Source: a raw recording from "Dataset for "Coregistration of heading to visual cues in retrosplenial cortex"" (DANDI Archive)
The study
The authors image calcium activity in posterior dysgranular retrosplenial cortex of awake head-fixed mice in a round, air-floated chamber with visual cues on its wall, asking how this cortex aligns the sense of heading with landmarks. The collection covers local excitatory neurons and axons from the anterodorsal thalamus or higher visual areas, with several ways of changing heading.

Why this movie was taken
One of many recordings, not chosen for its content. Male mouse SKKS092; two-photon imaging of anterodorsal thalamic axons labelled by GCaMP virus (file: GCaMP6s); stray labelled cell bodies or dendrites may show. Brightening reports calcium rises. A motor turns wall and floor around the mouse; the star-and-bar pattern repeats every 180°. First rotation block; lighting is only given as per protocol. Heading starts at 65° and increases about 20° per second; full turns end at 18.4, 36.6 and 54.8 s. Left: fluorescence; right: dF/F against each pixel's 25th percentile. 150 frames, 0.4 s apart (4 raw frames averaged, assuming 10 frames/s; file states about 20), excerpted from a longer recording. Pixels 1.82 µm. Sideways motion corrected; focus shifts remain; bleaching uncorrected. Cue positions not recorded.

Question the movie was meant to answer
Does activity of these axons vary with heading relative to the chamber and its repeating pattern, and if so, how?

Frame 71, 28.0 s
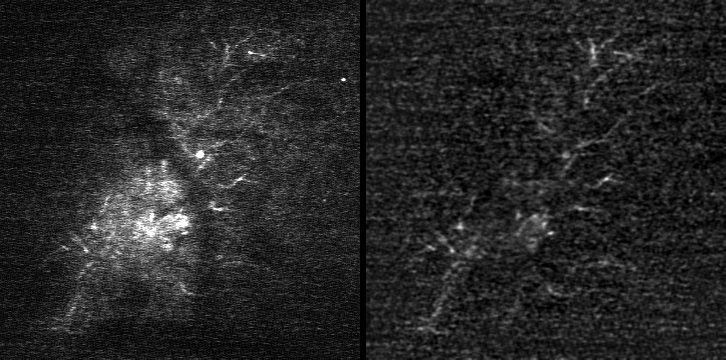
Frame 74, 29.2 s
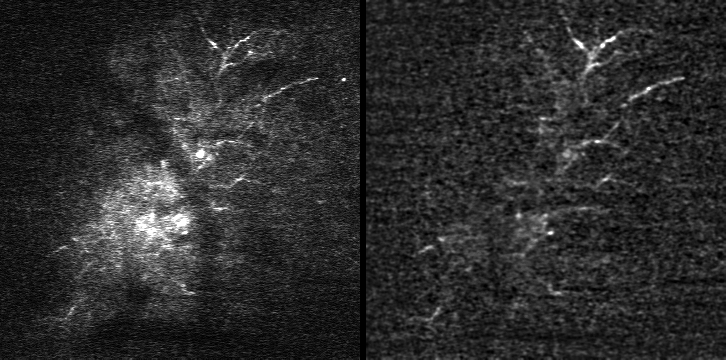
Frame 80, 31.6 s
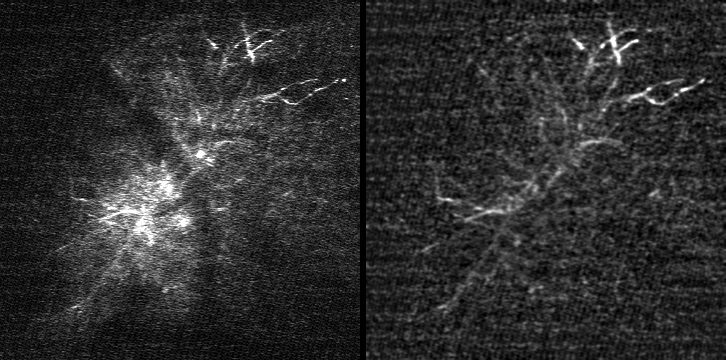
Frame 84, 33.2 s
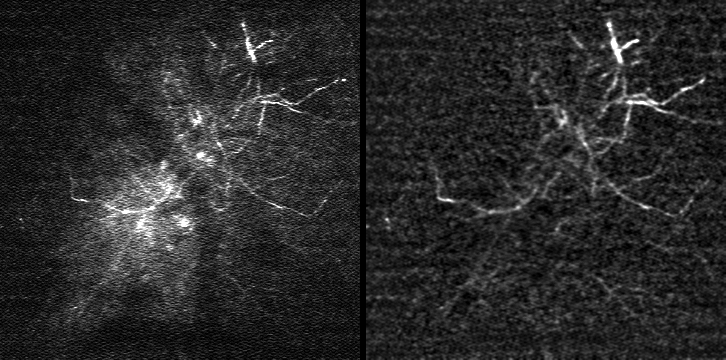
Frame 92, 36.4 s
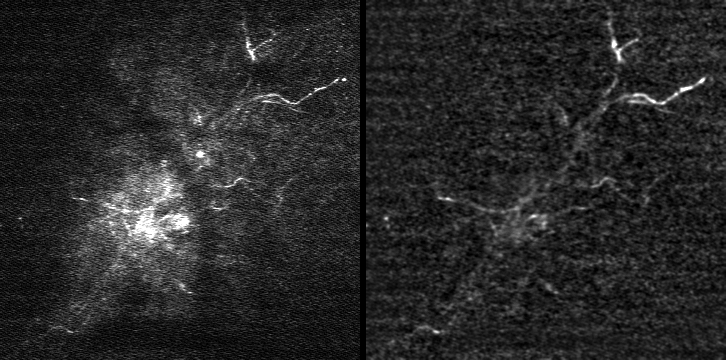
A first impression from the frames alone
The order in which processes appear runs forward and then backward, although the chamber turns one way. Seen: the short fibre and core puncta (28.0 s) lead to the fork and beaded fibre (28.4-30.4 s), then the crossing process and looping fibre (31.6 s), then the wide network (33.2-34.0 s). The order then roughly unwinds: network gone and crossing/looping left (35.6-36.4 s), short fibre and puncta (36.4-38.8 s), fork and beaded fibre (39.6-40.8 s). A second approximate mirror follows: short fibre (38.8), fork (40.8), opening pair (41.2-42.4), fork (45.6), short fibre and puncta (47.2). Inference: steady rotation in one direction should replay head-direction cells in one order. A reversing order is what a focal plane moving up and down through calcium-loaded arbors would give. An internal heading estimate that swings back is a less likely but more interesting alternative. The notes mention depth movement but not this reversal.

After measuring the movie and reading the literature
Axons' apparent backward order is mostly not there
While a chamber turned one way around a mouse, thalamic axons seemed to light up in an order that then ran backward, but in the one return that could be timed clearly two key groups came on in forward order, and only one branching set of fibres looked symmetrical in time; the cause of the sequence was not tested directly.

Untested first: no depth stack, second label, pupil or running record, axon identity or full-rate movie was available, so the cause is inferred.

The movie shows thalamic axons in retrosplenial cortex lighting up in turn while a motor rotates the chamber one way. The first reader saw the order run forward, then backward, and proposed a focal plane moving through glowing arbors.

The processes are real. Core puncta and a short fibre brighten near 28, 36 and 46 s. A fork and beaded fibre brighten near 28, 40 and 46 s. A Y-shaped fork, looping fibre and crossing process share one bout at 31-37 s, with a network inside it at 32-35 s.

A mirror needs the fork before the puncta on the way back. Instead puncta start at 36.3 s and the fork at 39.9 s. Puncta are first in 3 of 3 passes, but only this lead exceeds one 0.4 s frame. The second proposed mirror, near 43 s, shows no order correlation (rho 0.01).

One part does look symmetrical. The crossing process brightens at 32.0 and 35.2 s around the network peak, and pixel order across 33.6 s is negative (rho -0.53, 30 blocks). Without that arbor it is +0.15 (p=0.51), so neither mirror nor forward repeat is proved for the rest. No random-removal control was run. A whole-frame mirror score fails to beat shuffled blocks in 6 of 6 movies, this one included (p=0.17).

Focus alone fits poorly. In three bouts with similar puncta, the fork is on, off, on, and the Y off, half-bright, off. This assumes steady calcium loading. Texture similarity leans toward the focus account and changes after 51 s, the spot test is weak, and a partial focus contribution stays possible.

My reading, about 65%, is that separate overlapping transients were read as one list. The Y and loop last 4 s beyond some others, which may be continued firing and not slow decay. A backward swing of internal heading is about 5%.

Processing matters. Averaging four raw frames hides leads below 0.4 s. The excerpt is 600 of 7550 frames, so repeats are few. Single-plane imaging leaves depth unknown, and baseline scaling and clipping alter apparent strengths, though they cannot create a 3.6 s lead.

Nearest opened work is PMC10060160 on thalamic heading drift and resets; PMC7318612 covers axial artefacts. The source passages read report averaged single-peaked tuning, not within-turn order. Nothing new is established. A side lead, puncta peaks at 158, 161, 93, 87 and 97 degrees modulo 180, rests on five events and has no whole-frame support.

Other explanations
1. Focus moving up and down through calcium-loaded arbors as the main cause: about 15%. For: texture outside active processes is more alike between 28.8 and 41 or 47.6 s (0.664, 0.691) than 28.8 and 33.6 s (0.615), in the direction the rival predicts; it drops after about 51 s (29 vs 54 s: 0.484). Those pixels may hold out-of-focus activity. Against: point (b). Spots s3 and s6 do not share one up-and-down course (s3 104, 113, 88, 80; s6 91, 65, 75, 91 over 28-31, 31.6-35, 35.2-39, 39.2-42.8 s), but their frame noise is about 14 units and the brightest spots are saturated in 27-91% of samples, so this test is weak. Residual sideways shift is at most 0.4 px, which says nothing about depth.

2. A partial focus contribution, for example to the crossing process dimming at 33-34 s: about 35%, compatible with the best explanation. Two axons or two bouts fit as well.

3. Internal heading swinging back near 33-34 s: about 5%. A single swing predicts fork before puncta on return; the one resolved return shows the opposite. Unequal durations could hide it; no decoder was available.

4. Half-turn (cue-repeat) locking of the puncta/short-fibre group, separate from reversal: about 20%. Puncta peaks modulo 180 degrees: 158, 161, 93, 87, 97 (5 peaks, two clusters about 65-70 degrees apart). Against: no half-turn peak in whole-frame similarity, few events, noticed after looking.

5. Recording fault: fringe noise is present but does not make localized fibres. Spliced or repeated frames were not specifically tested.

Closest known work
Nearest, opened in passages: PMC10060160 (Ajabi et al. 2023). Calcium imaging of thalamic head-direction populations with controlled cue rotation; drift in darkness and resets as continuous rotations of the represented heading. Same: thalamic head-direction signals, moving landmark. Differs: decoded populations, versus unidentified axon pieces over three turns. What is left as new here: nothing established, since the reversal is not shown.
PMC7318612 (passages opened): axial shifts of several microns alter the intensity of small synaptic structures in two-photon imaging. Same: the cause the first reader proposed. Differs: boutons in visual cortex, depth measured against a reference volume.
PMC9770022 (passages opened): rat ADN cells during rotation; directionality falls with speed, landmarks stabilise preferred directions. Differs: electrophysiology, physical rotation of the animal.
PMC10082791 (source, passages opened): averaged tuning only, in what was read.
PMC10932540 (search result only, not opened): near-synchronous heading coding in ADN and retrosplenial cortex.

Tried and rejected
NMF with a penalty argument failed; rerun without it. Whole-frame mirror score: peak not above block shuffles. Bright spots as focus monitors: brightest saturated, others noisy, one contaminated by nearby puncta. Texture outside active processes as a depth coordinate: contaminated by fringes and residual activity; it leaned toward the focus rival but gave no clean depth measure. First order test, 26-34 vs 34-44 s, gave rho -0.60 (CI -0.74 to -0.39), which looked like a mirror; a tighter window gave +0.24 (CI -0.37 to 0.63), and passes 2 vs 3 gave 0.02. Requiring a true dip between peaks left the result negative (block rho -0.53 at 33.6 s); only removing the double-peaked arbor made it vanish. Splits at 38.8-39.6 s give positive block rho 0.68-0.80, so the sign depends on the split. Not run: random-arbor removal control, repeated-frame check, fit of a one-dimensional depth model.

